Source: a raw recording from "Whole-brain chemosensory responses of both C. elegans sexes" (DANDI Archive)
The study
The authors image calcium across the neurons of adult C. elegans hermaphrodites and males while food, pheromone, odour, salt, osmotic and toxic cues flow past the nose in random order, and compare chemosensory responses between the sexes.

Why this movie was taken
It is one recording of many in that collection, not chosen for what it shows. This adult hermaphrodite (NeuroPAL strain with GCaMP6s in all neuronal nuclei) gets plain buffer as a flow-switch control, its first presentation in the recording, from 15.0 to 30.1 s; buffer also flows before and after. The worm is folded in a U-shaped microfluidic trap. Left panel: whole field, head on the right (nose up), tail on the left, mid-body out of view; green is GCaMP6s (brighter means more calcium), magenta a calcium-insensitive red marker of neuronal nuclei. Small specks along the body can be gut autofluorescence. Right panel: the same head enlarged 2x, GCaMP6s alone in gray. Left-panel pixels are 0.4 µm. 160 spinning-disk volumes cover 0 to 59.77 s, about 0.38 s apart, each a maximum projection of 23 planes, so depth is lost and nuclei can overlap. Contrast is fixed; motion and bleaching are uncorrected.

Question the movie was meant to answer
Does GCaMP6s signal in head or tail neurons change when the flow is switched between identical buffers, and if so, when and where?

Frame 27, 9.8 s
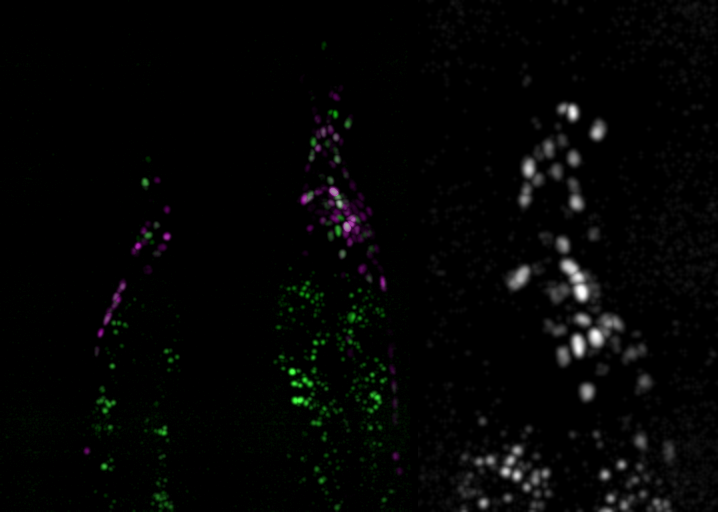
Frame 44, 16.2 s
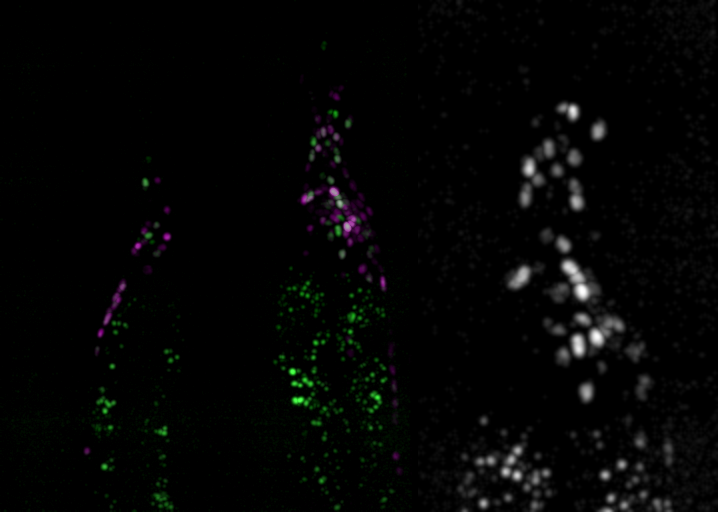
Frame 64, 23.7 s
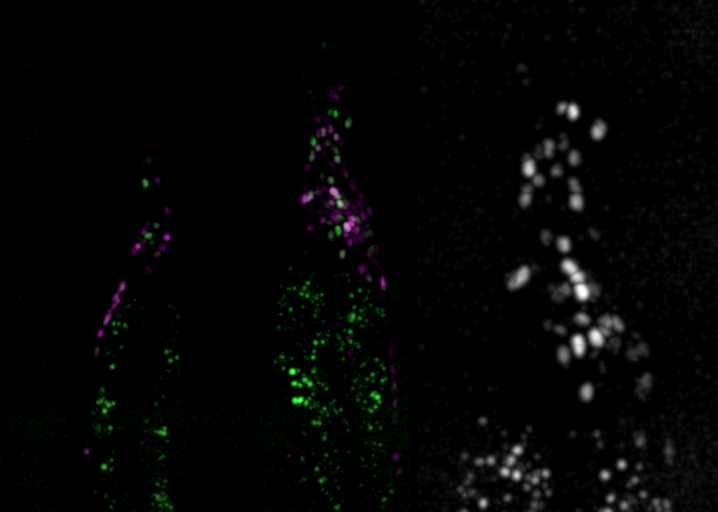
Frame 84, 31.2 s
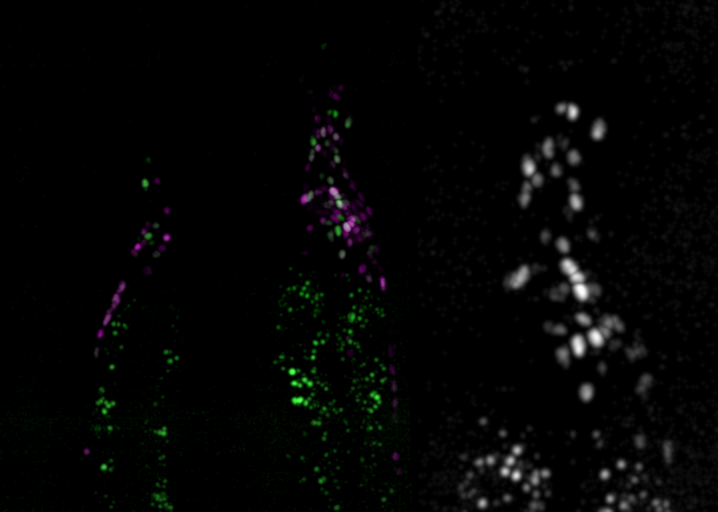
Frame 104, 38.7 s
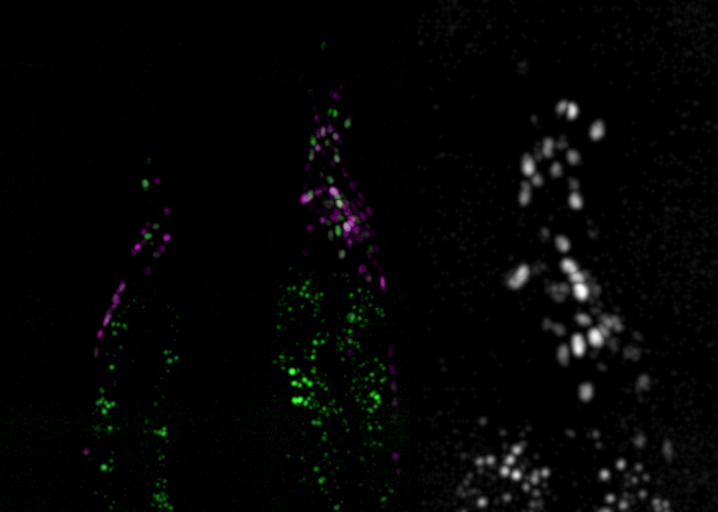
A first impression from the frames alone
A single far-anterior neuron follows a buffer-to-buffer switch with a sustained plateau. As measured in the notes, this nucleus is flat before 15.0 s, climbs from about 16 s to about 2.4 times baseline by 19 s, holds until 30.1 s, starts down within about 1 s of the return and is near baseline by 38 s. It then stays there to the end. Its neighbours do not step with it, so a regional depth shift is unlikely. Identical buffers add no intended ligand, so the cell may sense flow or pressure, a trace chemical, oxygen or temperature difference between the lines, or this may be coincidence. A plateau as long as the presentation fits a lasting difference between streams better than a brief valve startle. If it recurs, part of the response to real cues in this cell could be caused by switching.

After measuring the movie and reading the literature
Foremost head neuron responds to "plain buffer"
When the flow at a worm's nose was switched between two supposedly identical buffers, a nerve cell at the very front of the head more than doubled its signal until the flow was switched back; this was seen in both buffer-control worms opened, and on a closely similar time course in one male given salt.

In 2 of 2 worms given plain buffer, a nucleus at the front of the head brightens about 1.5 s after the switch, holds a plateau, and fades after the return. In the main worm it rises 2.45-fold, in the second 2.1-fold, floor-subtracted. Because I located the cells by searching, I repeated the search at 21 other start times: the best response was z 8.4 and 7.0 at the switch, and never above 3.3 elsewhere. One of four other cues, 450 mM salt in a male, gives a near-identical plateau (z 9.4 against 4.1). Odour, food and copper do not, but those are different worms in which I could not be sure of the same cell.

Several measurements limit this. A second, fainter spot 9-12 px away steps in both buffer worms, so "a single neuron whose neighbours stay flat" is too strong; only the bright neighbour is flat. The cell sits differently beside that neighbour in the main worm than in the others. An automatic nucleus test missed it in the second worm, and correlation alone did not beat chance. The two buffer worms share a date and slot, so they do not exclude one badly filled line.

Could the image processing make it? Maximum projection hides depth and could let another cell overlap, but it cannot easily raise one nucleus with both switches while the bright neighbour stays flat and the centroid moves under 1 px. Smoothing and the one-minute excerpt do not create a step, though the excerpt prevents testing later presentations. I had no single planes.

The step is in the magenta channel, captioned calcium-insensitive. I infer the labels are exchanged: 66 of 348 nuclei vary strongly in magenta against 35 in green. This is not uniform; magenta varies more in only 207 of 348, and in fewer than half in the odour and copper movies.

The cause is untested. I favour, at about 40%, a lasting salt difference between the two streams, read by a pharyngeal cell. The nearest paper opened shows I3 giving tonic, reversible cation responses (PMC12087990). Against I3 are the weak food response and the apparent pair; paired I2 is an alternative (PMC9521893). Flow sensing (20%) and a wrong or contaminated reservoir (15%) remain. What is new, if anything, is such a plateau to nominally identical buffers.

The source paper could not be opened. Decisive tests are NeuroPAL identification, later buffer and salt presentations of these worms, and feeding both lines from one reservoir. Until then, the claim covers this cell in two buffer worms from one day.

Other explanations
1. Flow, pressure or swallowing sensed by the cell, 20%. For: nominally identical fluids. Against: a full 15 s plateau, and no step in 3 of 4 other switched cues; but those are other worms, two male, with uncertain cell matching, and lines may differ in flow. Needs both lines fed from one reservoir.
2. Wrong label or wrongly filled or contaminated reservoir, 15%. For: h7 and h9 share a date and volume window 623-782, so are not independent days, and match the NaCl trace. Against: no sign of it in the record.
3. Temperature, oxygen, or carry-over from the previous cue, 17%. Not testable here.
4. Spontaneous coincidence, 3%. For: other nuclei fluctuate, and h7 changes state near 10 s. Against: two buffer worms, and neither buffer worm exceeded z 3.3 at other times.
5. A true change in a calcium-insensitive marker, 3%. The label says so; activity-like magenta changes in all but the quiet movies argue against it.
6. Motion, focus or projection, 2%. See full report.

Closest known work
PMC12087990 (opened), the nearest: I3 pharyngeal neuron responds tonically and reversibly to cations. Same: plateau lasting as long as the stimulus, and our NaCl worm responds. Differs: water-to-salt steps, identified cell, and reported supernatant response that our OP50 worm does not clearly show. Left as new: the same kind of plateau to a nominal buffer-to-buffer switch, in 2 of 2 worms, in an unidentified foremost cell.
PMC9521893 (opened in passages): I2 pharyngeal neurons sense H2O2 and light; it cites moderate responses to salt or odour. Same: a paired pharyngeal candidate. Differs: no buffer-switch response in the passages read.
PMC10494711: tried, not in the open collection.
PMC7939084, PMC6834590: not opened, abstracts in search results only; flow and microfluidic conditions alter sleep-like state, not this cell response.

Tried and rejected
The step in the green or gray GCaMP-labelled panel: not found. Regional motion or depth: flat bright neighbour and stable centroid. Network state change: many h7 nuclei change near 10 s, but the h7 cell stays flat until after 15 s. A nucleus in h9 anticorrelated with the presentation (x347, y213) begins to fall before the switch. "A single cell": not upheld, since a second faint spot steps in both buffer worms. Correlation as sole evidence: rejected as too weak. Other hits at the switch in h7 (2 nuclei, one in the tail) were not pursued; other start times there give up to 2.

